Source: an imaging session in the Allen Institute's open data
# The mouse quits and its visual cortex carries on

Twenty-six minutes into an hour of work, this mouse stopped answering. She had been licking for water whenever a flashing picture changed, and catching 83% of the changes. For the remaining 34 minutes she caught none, although she kept running and the pictures kept coming.

Her primary visual cortex hardly registered the decision. Its neurons told the pictures apart and marked each change much as before. What did move them was her body: a pause in running cut inferred firing by about a third in one thin band of cells, about 200 µm down. At and below that depth lay a second surprise, a population that fires when a particular picture has just disappeared.

## The circuit and the experiment

Primary visual cortex receives the eye's signals through the thalamus, mainly in layer 4, and passes them up to layers 2 and 3. This six-month-old female carried a calcium indicator, jGCaMP8s, targeted to the cell bodies of excitatory and inhibitory neurons alike. The two kinds cannot be told apart here.

Eight planes through one column, 400 µm wide, were imaged about 11 times a second and yielded 3,549 neurons. "Upper cells" are the 1,516 at 31–147 µm. "The band" is the 1,148 cells in the two most crowded planes, at 197 and 224 µm. One plane lay between these groups, and the deepest, at 268 µm, held sparser, larger cells. The band may be layer 4, but its recorded depth is shallow for that layer and no anatomy confirms it. Activity is given as the percentage rise in fluorescence over baseline (ΔF/F), and differences as percentage points. "Inferred firing" is that signal with the slow decay of calcium removed.

The session belongs to a training stage of the Allen Institute's change-detection task. One of eight natural pictures flashed for a quarter of a second, with half a second of grey between flashes. After a series of at least ten flashes another picture took over, and a prompt lick earned water. Licking early delayed the change, and a few changes came with a free drop. Five minutes of grey screen came before and after the task, and a short repeated film closed the session. The logged picture times ran one second late and were corrected against the rig's timing signals.

Pictures excited 46% of the neurons, meaning that at least one reliably raised activity five points or more above its grey-screen level. The share rose from 19% in the top plane to 69% in the deepest. O'Herron and colleagues (2020) found a similar gradient with gratings. Most of the remaining cells were visual too, since 74% of them followed the film reliably.

## 1. Quitting changes the gait but spares the visual response

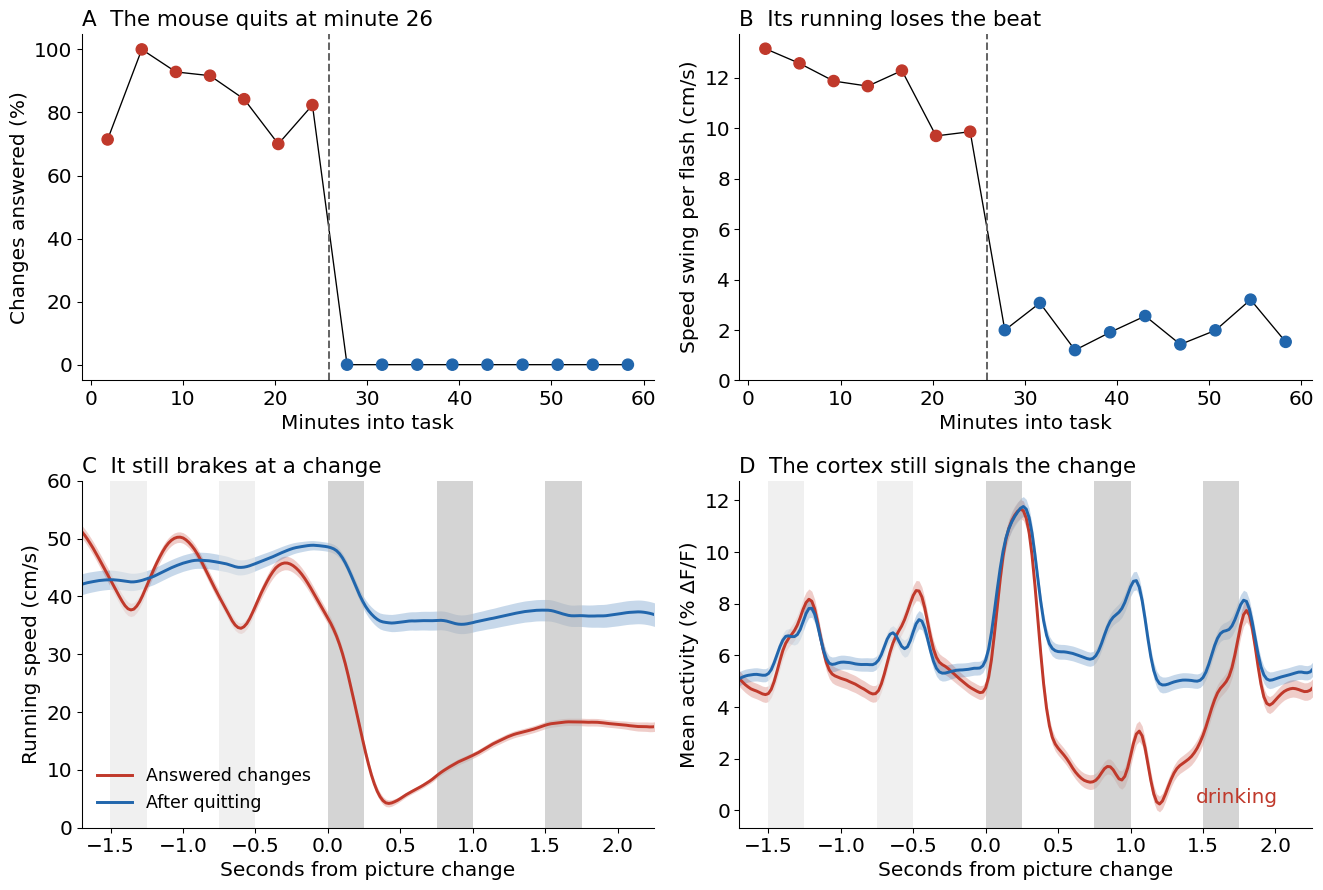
Grey bars in the figures mark flashes, darker for the new picture. While working, the mouse answered 77 of 93 changes, typically in 0.48 s, and licked at 13% of comparable unchanged flashes. She also ran in time with the screen, slowing into each flash and speeding up in each gap, with a swing of 11.5 cm/s. It looks like preparation to stop and lick.

The rhythm ended when the answers did, its swing falling to 1.8 cm/s. She answered none of the next 162 changes that required a lick. Yet her mean speed barely fell, from 35 to 32 cm/s, as faster sprints made up for standing still a fifth of the time. She licked at all 16 free drops given in that period. When running she even went on braking at changes, by 12 cm/s against 3 cm/s at repeats. The changes were therefore still reaching her motor system. She had received about 0.56 ml of water, so reduced thirst is a reasonable guess at the cause.

During running, cells driven by the flash responded to their preferred picture with 39% ΔF/F before she quit and 40% afterwards. The change signal was no weaker either, adding 2.9 points to mean activity when she answered and 4.0 points after she quit. A readout of the population, fitted only to the working period, named the picture on 99% of later repeat flashes while she ran.

Some details did differ. Single changes could be told from repeats with 92% accuracy during work and 86% afterwards, and a readout carried over from work managed 79%. During work, the change signal also tended to be weaker on the 16 misses than on the hits. Her sharper braking on hits may contribute to both effects. Neither seems large enough to explain a fall from 83% to zero, which points to a decision made beyond these cells.

## 2. Deep cells report the picture that has just gone

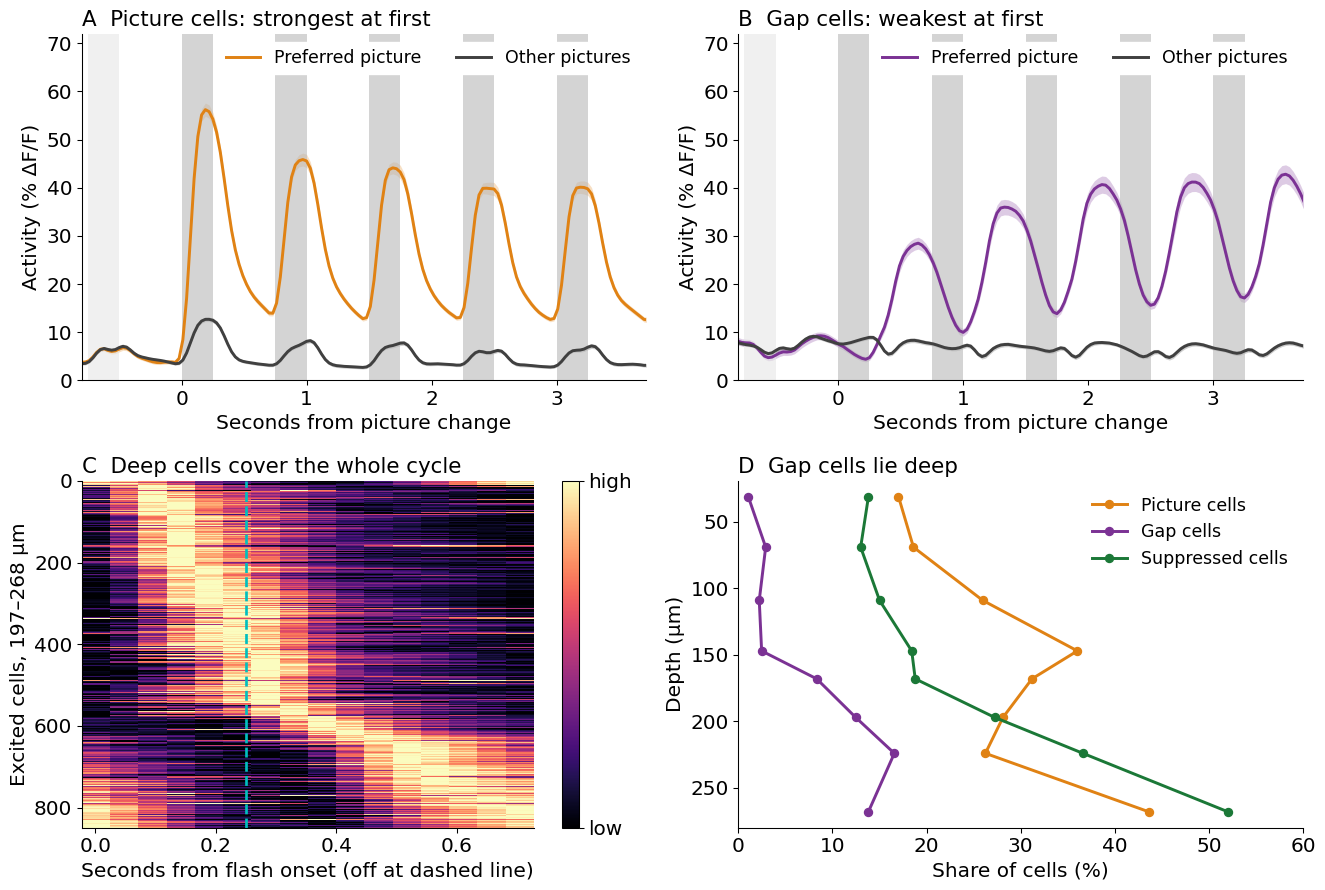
Excited cells spread their peaks across the whole flash cycle (panel C, ordered on one half of the trials and shown for the other). At one end were 1,035 "picture cells", clearly more active during the flash. At the other were 298 "gap cells", clearly more active in the grey that followed. Another 305 fell between.

Picture cells reached their peak inferred firing about 0.14 s after the flash began. Gap cells peaked at about 0.47 s, more than 0.2 s after it had ended. When the next flash was due, their fluorescence still stood at 81% of its peak, against 10% in picture cells.

Gap cells were selective: 68% were excited after only one of the eight pictures. From their activity alone, with the screen blank, the preceding picture could be named 88% of the time, where chance is 12.5%. The fading calcium of picture cells named it as well, but in gap cells the signal was a fresh rise. They made up 14% of neurons at 197–268 µm but only 2.4% of upper cells. The contrast holds among excited cells, at 26% against 7%.

Lingering calcium cannot explain a signal that falls during the picture and rises afterwards. Nor can the mouse's rhythmic gait. Of gap cells identified while she worked, 95% kept their timing after the rhythm had gone, and 90% of all gap cells kept it while she stood still. The rise belonged to the cell bodies, as the surrounding tissue usually dimmed at that moment.

The likeliest mechanism is a rebound. On its first appearance, a gap cell's preferred picture held it below its level for other pictures, at 5.6% against 8.4% ΔF/F. This dip occurred in 69% of gap cells. A picture that leaves the retina adapted makes plain grey look like its negative, and cells tuned to that negative would behave in this way. Release from inhibition within the cortex would fit as well.

Other work describes related cells. VIP interneurons ramp up between familiar pictures in this task (Garrett and colleagues, 2020). Huang and colleagues (2026) found that ramps between stimuli in passive mice reflect recovery from the last stimulus, not prediction of the next. No flashes were omitted here, so anticipation could not be tested directly.

## 3. Repetition weakens picture cells but largely spares gap cells

Picture cells fired about 2.1 times as much to the first flash of their preferred picture as to later ones, and nearly all of the drop came by the second flash. In fluorescence the ratio was about 1.4 (panel A above). Across the column, 36% of neurons responded more to a change than to a repeat, and only 1.5% responded less. This is the standard result. Hu and colleagues (2021) showed that a network with depressing synapses can solve the task and resembles the recorded cortex.

Gap cells did not fade in this way (panel B). In changes without licking, their fluorescence after the first flash was 56% of its eventual size, and it levelled off by the fourth.

Little of that climb reflects a general growth in firing. Calcium accumulates from one cycle to the next, and cells recognised by their response to repeats tend to favour repeats. Among cells picked equally on first and later flashes, the first inferred firing of gap cells was 93% of its final level, while picture cells still began at 1.9 times theirs. Gap cells as a group held roughly steady.

Adaptation could explain the difference, since a process that weakens the response to a picture need not weaken its negative. The cortex then has two records of the last picture: weakened responses, and active firing in the gap. Whether the mouse uses the second is unknown. It was fully present when she had stopped answering.

## 4. The average picture suppresses about as many cells as it excites

Averaged over the flash cycle, a typical picture excited 6.0% of neurons and pushed 5.6% at least five points below their grey-screen level. A quarter of all cells were suppressed by at least one picture. That share climbed from 15% among upper cells to 52% in the deepest plane (panel D above).

Suppression was strong and specific. Affected cells typically fell from about 10% ΔF/F on grey to about zero, and in 83% of cases they stayed down through the gap. The typical suppressed cell was held down by just one picture, and 53% of them also counted as excited. Two pictures each suppressed a tenth of the column, while the weakest suppressed 2.5%. The effect survived matching for running and was present in the cells' uncorrected fluorescence.

A picture therefore mostly changes which cells are active. Mean activity during running was 6.4% with pictures and 6.1% on grey. Selective inhibition, or withdrawal of a steady input, could do this. The depth gradient largely reflects that deep cells were more active on grey and had more to lose. Among cells above 8% ΔF/F on grey, pictures suppressed 70% of upper cells, 55% in the band and 70% in the deepest plane.

## 5. One band depends on running and dips as she stops to lick

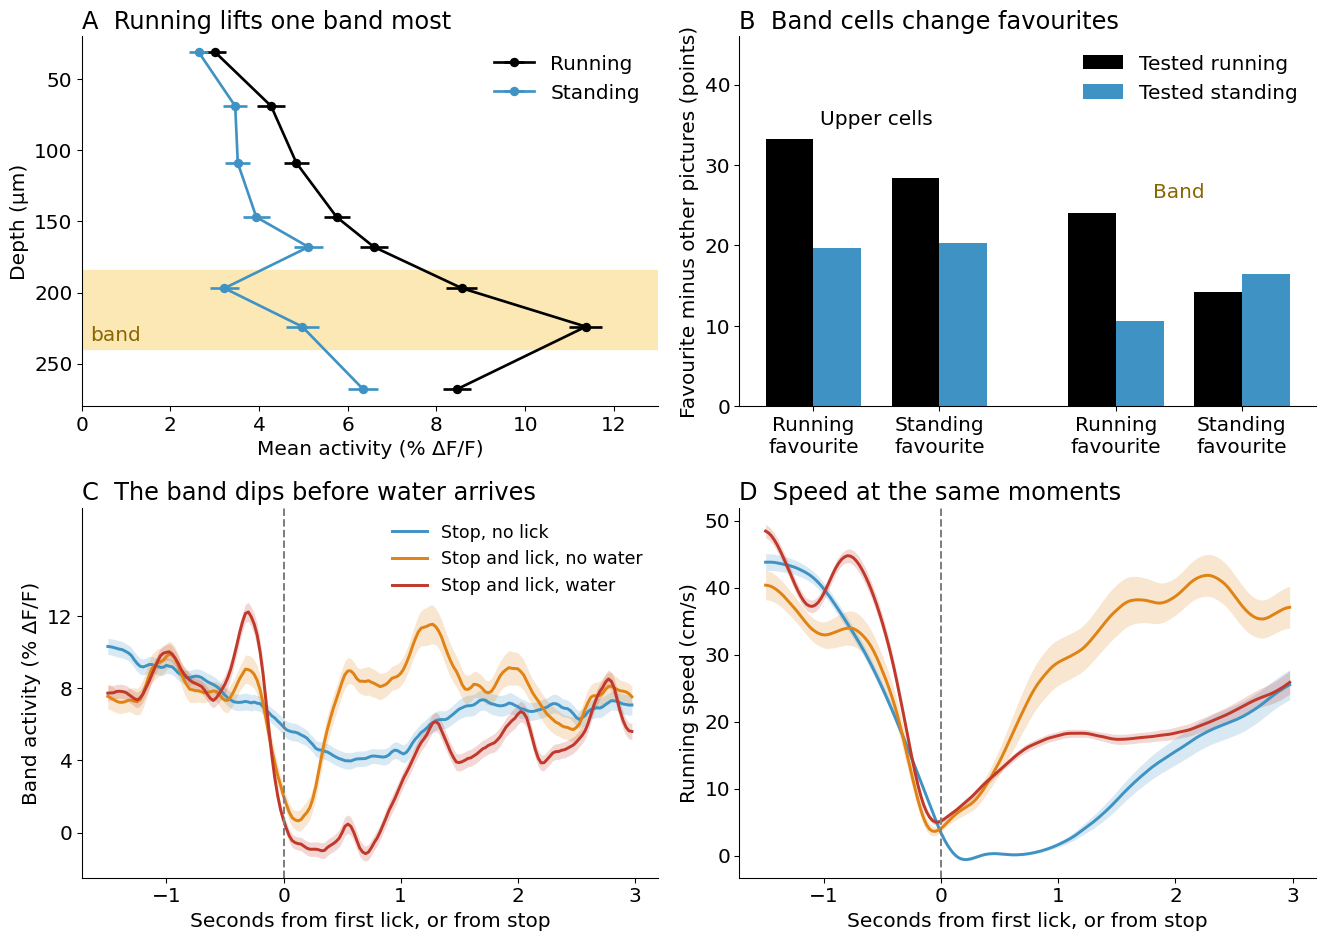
After quitting, the mouse alternated sprints with short pauses, so running and standing could be compared within the same series of one picture. Running lifted the band from 4.1% to 10.0% ΔF/F, and the upper cells only from 3.6% to 4.9% (panel A). The planes just above and below the band gained 1.5 and 2.1 points, against its 5.9. Zero ΔF/F is not silence: in inferred firing, a pause cost the band 36% and the upper cells 15%.

Running reliably raised activity in 61% of band cells and lowered it in 8%. Among upper cells the shares were 26% and 16%. Speed mattered little once she was running. The band's rise was broad, with about three quarters of it coming from cells that the current picture did not excite.

Selective responses, a cell's favourite picture minus the others, grew about equally at these depths: 1.5-fold in the band and 1.6-fold above it, taking each state's own favourite. What set the band apart was that its favourites changed (panel B, well-tuned cells). Running more than doubled the response to a band cell's running favourite but did not raise the response to its standing favourite. Allowing for noise, running and standing patterns correlated at 0.67 in the band and 0.90 in upper cells.

The band dipped furthest when she stopped to lick (panels C and D). In the second after earned water, it fell from 8.5% to about zero, nearly halving its inferred firing, while upper cells fell from 4.5% to 2.6%. The water did not start the dip, for the band was down to 1.8% just before the drop arrived. In 34 stops with an unrewarded lick it fell almost as far, to 1.1%, but recovered within half a second as she ran on. In 108 stops without licking it fell only from 9.4% to 4.3%.

Movement of the brain is an unlikely source of the running effect. It appeared in two adjacent planes, was much weaker in their neighbours, and shrank to 1.8 points on a grey screen, where the band stayed active through pauses. The effect thus depends on what she sees. Running is known to strengthen responses in the visual thalamus (Aydın and colleagues, 2018), which could supply the gain common to all depths. The band's changed favourites need something more, perhaps a shift of gaze when she stops. The licking dip is less secure, since a blink, an eye movement or jaw-driven motion could contribute.

## 6. Preferences drift, and the band is least stable

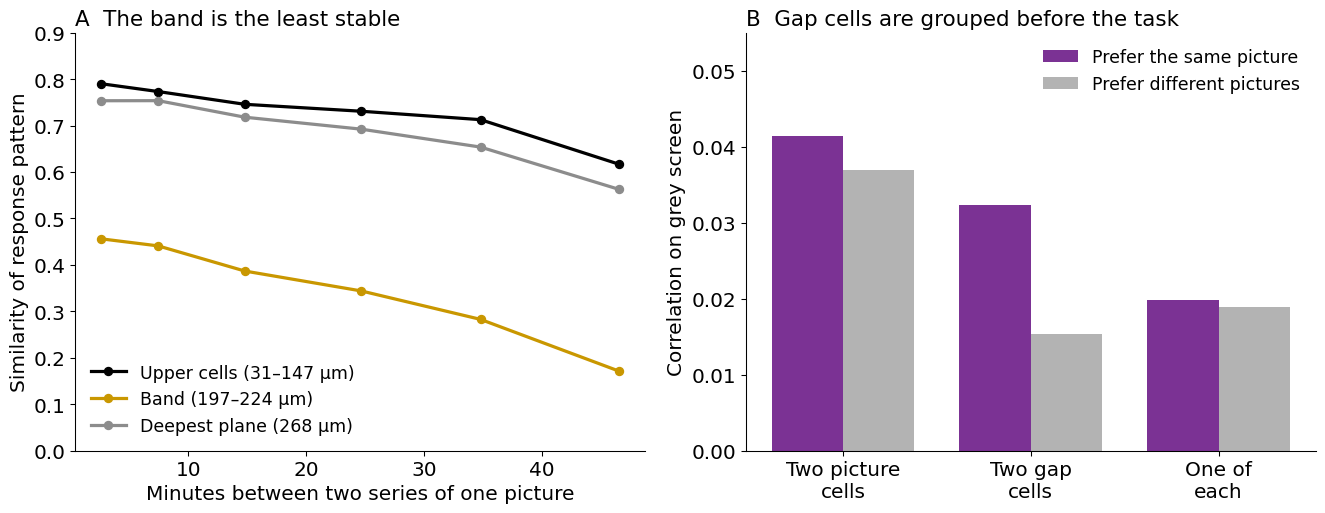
Among excited cells, 62% preferred the same picture before and after minute 26, counting only flashes during running. When the two samples were interleaved in time, 79% agreed, so the shortfall reflects real change. Weakly tuned cells did most of the switching. Of the 174 most strongly tuned, 95% kept their favourite.

The drift did not wait for her to quit. The correlation between population responses to the same picture fell by about 0.04 for every ten minutes of separation, with no distinct step at minute 26. Preferences moved most early on, while she was still working. The strongest gap responses also grew, from 24 points in the first quarter of an hour to 37 in the last, while the strongest flash responses stayed at 39.

The band stood out again (panel A). In upper cells, two series of the same picture gave patterns correlated at 0.79 when under five minutes apart, and 0.62 when over 40 minutes apart. In the band the values were 0.46 and 0.17. Band cells were not simply noisy, since within a series their pattern repeated at 0.80. Much of their instability was fast, already present between series less than a minute apart. Only 54% kept their preferred picture, against 70% of upper cells. The focal planes ended within 1.5 µm of where they began, and changes in a cell's resting brightness did not predict changes in its tuning.

My guess is that the eye moved. Cells near the thalamic input tend to care exactly where light and dark edges fall, so a small shift in gaze would reshuffle them. Cells that pool over position would be steadier. Behavioural state is known to contribute to apparent drift (Sadeh and Clopath, 2022), and without eye measurements this session gives no grounds for invoking learning.

## 7. Gap cells form groups before the day's first picture

Cells shared their moment-to-moment fluctuations weakly but widely. With the effects of picture and running set aside, the average pair correlated at 0.046, roughly 30% of it from slow swings that may be partly vascular or optical. Running accounted for a few per cent of a cell's flash-to-flash variance, and cells on the other side of the column predicted 18% of what remained. Much of the sharing depended on the picture. In the band, other planes predicted about 20% of the variation when the relationship was taken from the same picture, but 6% when taken from another. Shifts of gaze would produce this pattern too.

Finer structure was present on the grey screen before the day's first picture (panel B). Gap cells that would later prefer the same picture correlated at 0.032, twice the 0.015 of gap cells with different preferences. The difference exceeded all 200 shuffles of the preferences. It held for cells in different planes and faded beyond about 200 µm of horizontal distance.

Picture cells showed a much smaller preference for their own kind, 0.041 against 0.037. A picture cell and a gap cell with the same favourite had essentially no special link, at 0.020 against 0.019. That argues against picture cells simply handing their activity on to matching gap cells. It fits separate small groups, each sharing an input that the picture's disappearance happens to drive. The correlations are small, and they cannot show whether earlier training built the groups.

## What this column suggests

In this one mouse, the visual cortex supplied much the same evidence whether or not she acted on it. Depth mattered more than effort. Upper cells gave a sparse, steady account of the picture on the screen. Deeper cells were more active on grey and more often carried the picture into the gap, and those in the band swung widely as she ran, stopped and licked.

She quit only once, so motivation cannot be fully separated from elapsed time or thirst. Identifying the cells and tracking the eye would help test the main guesses: that the band is the thalamic input layer, that gaze reshuffles its preferences, and that its gap cells are seeing an afterimage.

